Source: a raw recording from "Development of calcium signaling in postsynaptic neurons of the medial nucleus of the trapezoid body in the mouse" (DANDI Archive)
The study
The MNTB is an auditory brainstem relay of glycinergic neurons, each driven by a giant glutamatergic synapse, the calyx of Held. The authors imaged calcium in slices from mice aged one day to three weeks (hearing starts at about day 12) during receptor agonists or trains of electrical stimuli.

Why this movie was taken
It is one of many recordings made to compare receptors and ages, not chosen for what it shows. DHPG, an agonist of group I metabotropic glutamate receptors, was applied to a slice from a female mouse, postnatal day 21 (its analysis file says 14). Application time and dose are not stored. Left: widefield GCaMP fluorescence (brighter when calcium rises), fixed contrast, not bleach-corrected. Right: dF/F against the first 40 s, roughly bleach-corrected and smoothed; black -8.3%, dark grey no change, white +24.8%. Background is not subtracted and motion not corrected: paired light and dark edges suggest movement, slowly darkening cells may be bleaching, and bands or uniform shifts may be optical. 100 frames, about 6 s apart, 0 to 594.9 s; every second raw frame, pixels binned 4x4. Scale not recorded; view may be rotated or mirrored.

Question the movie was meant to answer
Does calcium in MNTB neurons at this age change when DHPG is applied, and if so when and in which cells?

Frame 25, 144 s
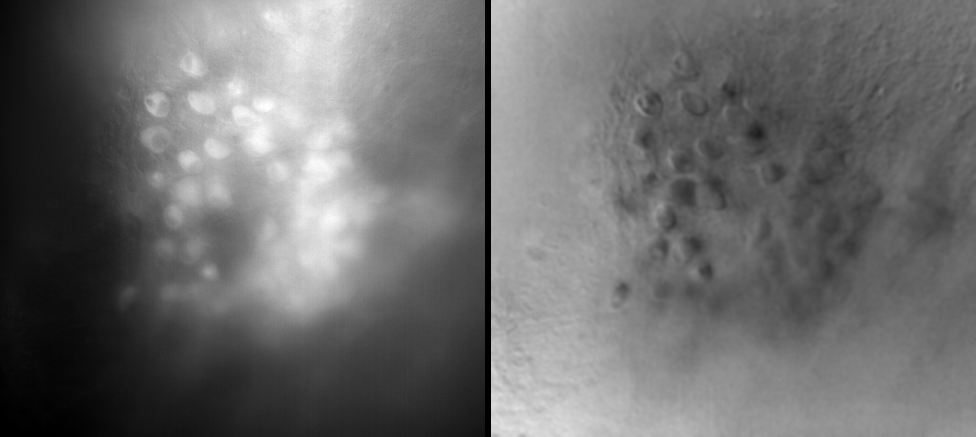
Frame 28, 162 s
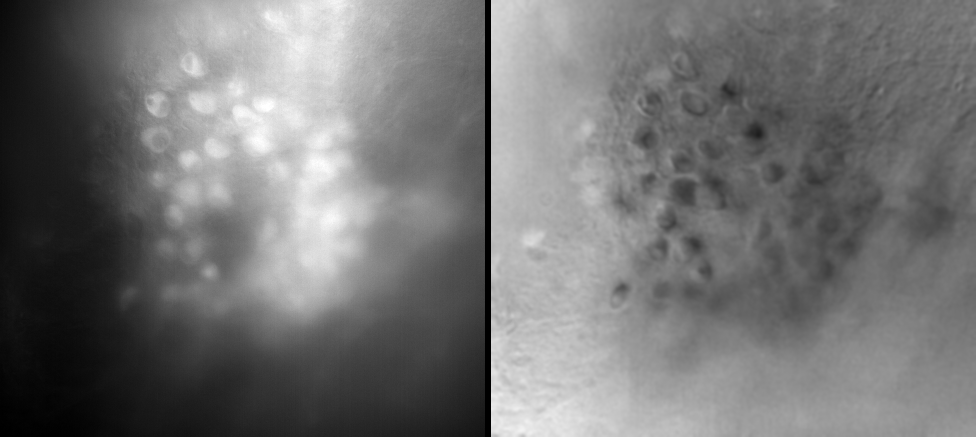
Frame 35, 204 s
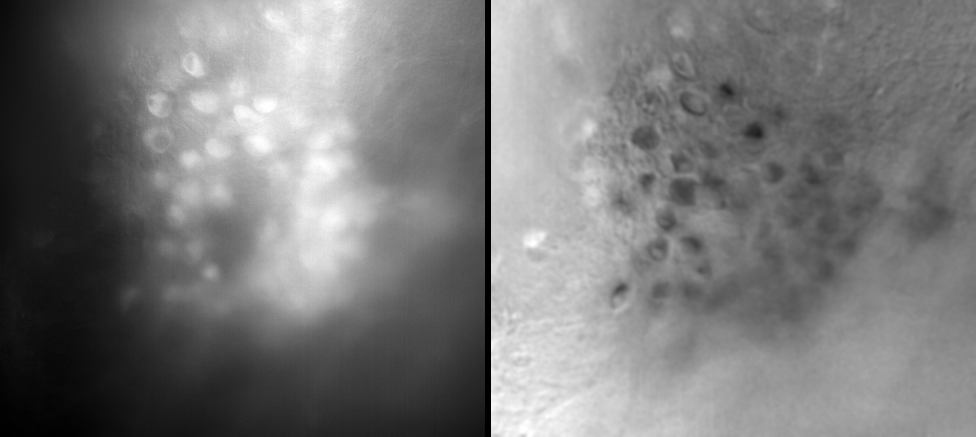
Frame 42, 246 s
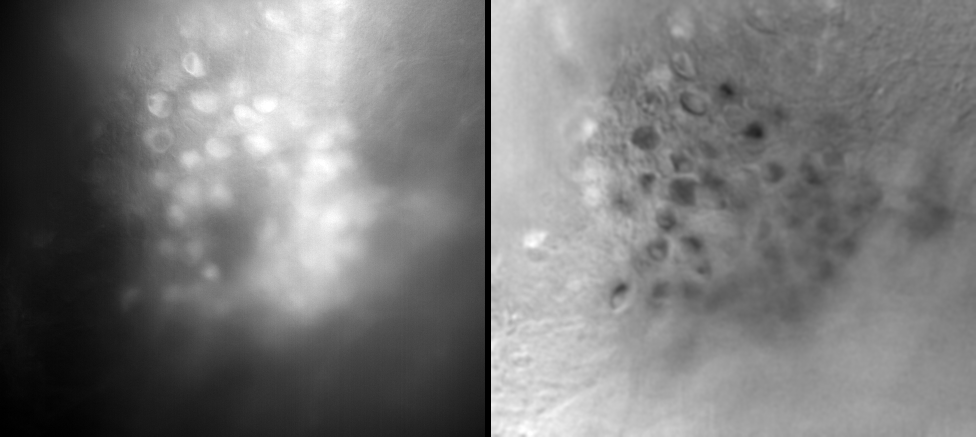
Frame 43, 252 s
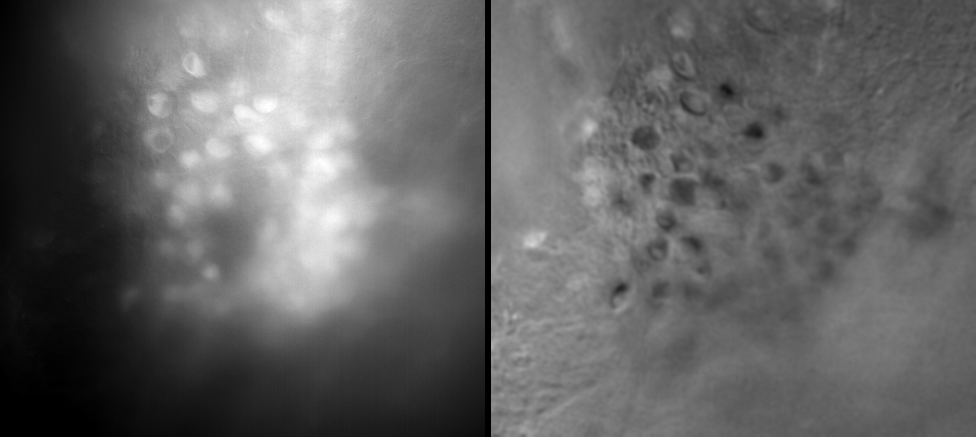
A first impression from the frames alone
Structures beside the focused MNTB neurons show a shared, reversible calcium rise that those neurons lack. Seen: several separate structures brighten from about 145-150 s, plateau to about 250 s, then fade together, keeping a third to a half of their rise at 300 s. The sharply focused principal cells stay dark or edge-outlined. The slice was back at its starting position sideways during the plateau, so drift is a poor explanation. Established: group I mGluRs can release stored calcium in neurons and astrocytes. Inference: at this age the main DHPG response may lie in glia, processes or another cell class, not in the focused principal somata. Cell identity and application time are unknown, and refocusing between 126 and 204 s could hide small somatic signals.

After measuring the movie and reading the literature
Dim spots beside MNTB neurons brighten during DHPG
In one slice from a three-week-old mouse, six dim spots, several of them cell-sized, at the edge of a brainstem sound-relay nucleus and between its cells brightened together for about two minutes in a recording with a glutamate-receptor drug, while none of 14 bright, focused relay neurons showed a detectable rise; the cause and the identity of the spots are untested.

What is missing comes first. These files hold no drug timing, vehicle control, depth series or cell markers, so neither the cause nor the identity of the bright spots can be tested. The one test of generality available, repetition at the same age, came out 0 of 2, in movies weakened by flicker and movement.

What is seen, in one slice: six of six hand-placed patches beside and between the focused MNTB cells brighten together. They stand 3.3-5.4% above their surroundings, leave baseline at 138-150 s, and in five of six fall to half at 288-312 s. An unselected search recovers three of the six among its reversible rises. Two margin patches are weak in raw contrast, and one patch does not recover.

A field-wide haze runs from 132 s to a sharp drop at 252 s and supplies most of the apparent 20% change in the dim region. It is probably drug solution or stray light (inference). The dF/F display exaggerates it, but the patches survive local subtraction, lag the haze and outlast its drop. Sideways position had returned by the plateau. Refocusing is less likely, because all six patches gain net light, yet it is not excluded: two have a weak negative surround, and focused-cell contrast falls and partly recovers over the same interval.

The focused neurons do not join in: 0 of 14 rise, all 14 regress slightly negatively, and the paper's mean P21 response would have added about 90 raw units. The optical loss of contrast could still hide a smaller rise.

What the patches are is inference. GlyT2-Cre drives the indicator, which makes glia less likely. Dim or deeper principal neurons are my leading reading (about 40%). Non-principal glycinergic neurons, such as small stellate or spindle VNTB cells, are possible (about 20%). The remainder is refocusing, haze optics and glia.

The nearest paper opened is the source, PMC13679670. It reports nearly absent DHPG responses at P21 from 8-12 in-focus cells per slice, which already explains the silent focused cells. New here are only six dim patches in one slice. They are a modest lead that in-focus selection may miss responsive cells. The P14 movie shows that focused neurons can respond visibly, and the AMPA movie is too disturbed by movement to show drug specificity.

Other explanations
1. Dim, deeper or healthier principal neurons respond; bright cells near the cut surface do not (high resting calcium, damage). For: variable Cre expression is stated in the paper, patches are blurred and soma-like. Against: 0 of 14 focused somata rise. Untested: depth, health. About 40%.
2. Non-principal glycinergic neurons (VNTB, SPN or periolivary edge). For: marginal position of most patches, tapered isolated cell, VNTB has small stellate or spindle GlyT2 cells. Against: two of six patches lie among or above the upper neurons; orientation and nuclear borders unknown. About 20%.
3. Astrocytes or other glia. For: mGluR5 in astrocytes elsewhere. Against: GlyT2-Cre driver, soma-sized patches; Cre leak is not excluded. About 10%.
4. Change of focus or bath level. For: coincides with a sideways excursion and a reversible fall in focused-cell contrast; weak negative surround at two of six. Against: net positive light at six of six, no reversible change in band ratio. About 17%.
5. Stray light, drug fluorescence or lensing of the haze. For: same interval. Against: local patches lag it and outlast its abrupt drop. About 13%.

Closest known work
Nearest: PMC13679670 (opened). Same recordings and drug; loss of DHPG calcium responses in in-focus MNTB neurons by P21. What is left as new: six dim patches in one P21 slice that brighten while 14 focused somata do not. It cites a similar decline in LSO (mostly absent by P17-19) and inferior colliculus; those works were not opened.
PMC4114201 (opened, passages): GlyT2-GFP mouse; small stellate or spindle glycinergic VNTB cells, some projecting to MNTB. A candidate cell type; no DHPG data in the passages read.
PMC5018520 (opened, passages): GlyT2-Cre acts in a subset of brainstem neurons; does not settle glial expression.
PMC4634333 and PMC10886878 (not opened, abstracts only): group I mGluRs in white-matter and cultured cortical astrocytes; bear only on the glial rival.
Eight searches found no paper on dim DHPG responders beside unresponsive MNTB principal cells.

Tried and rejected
- Could processing have made it? The dF/F panel (division by a dim baseline, no background subtraction, linear fade correction, 1.5 px smoothing) strongly exaggerates the haze in the dim margin. The patches survive local subtraction and appear in the fluorescence panel as raw contrast (isolated patch 17 to about 135 raw units; also). Binning and every-second-frame sampling cannot create a minute-long local rise. Selection by eye is a bias; the automatic search recovers three of six among its reversible blobs.
- Normalised sharpness dips at 132-246 s and seemed to support refocusing; haze inflates the mean. Un-normalised amplitude also dips, in all bands together, so some optical change remains possible.
- Raw 20% rise rejected as response size.
- Soma-minus-ring dF/F rejected for bright cells (haze bias); raw contrast used.
- First bump map missed the visible P14 responders; sliding onset maps find them.
- Blob counts in other movies (16-24) are mostly movement or flicker and are not evidence.
- Haze as receptor-driven calcium: unproven; it occurs twice in the blocker movie, but blocker order is unknown.

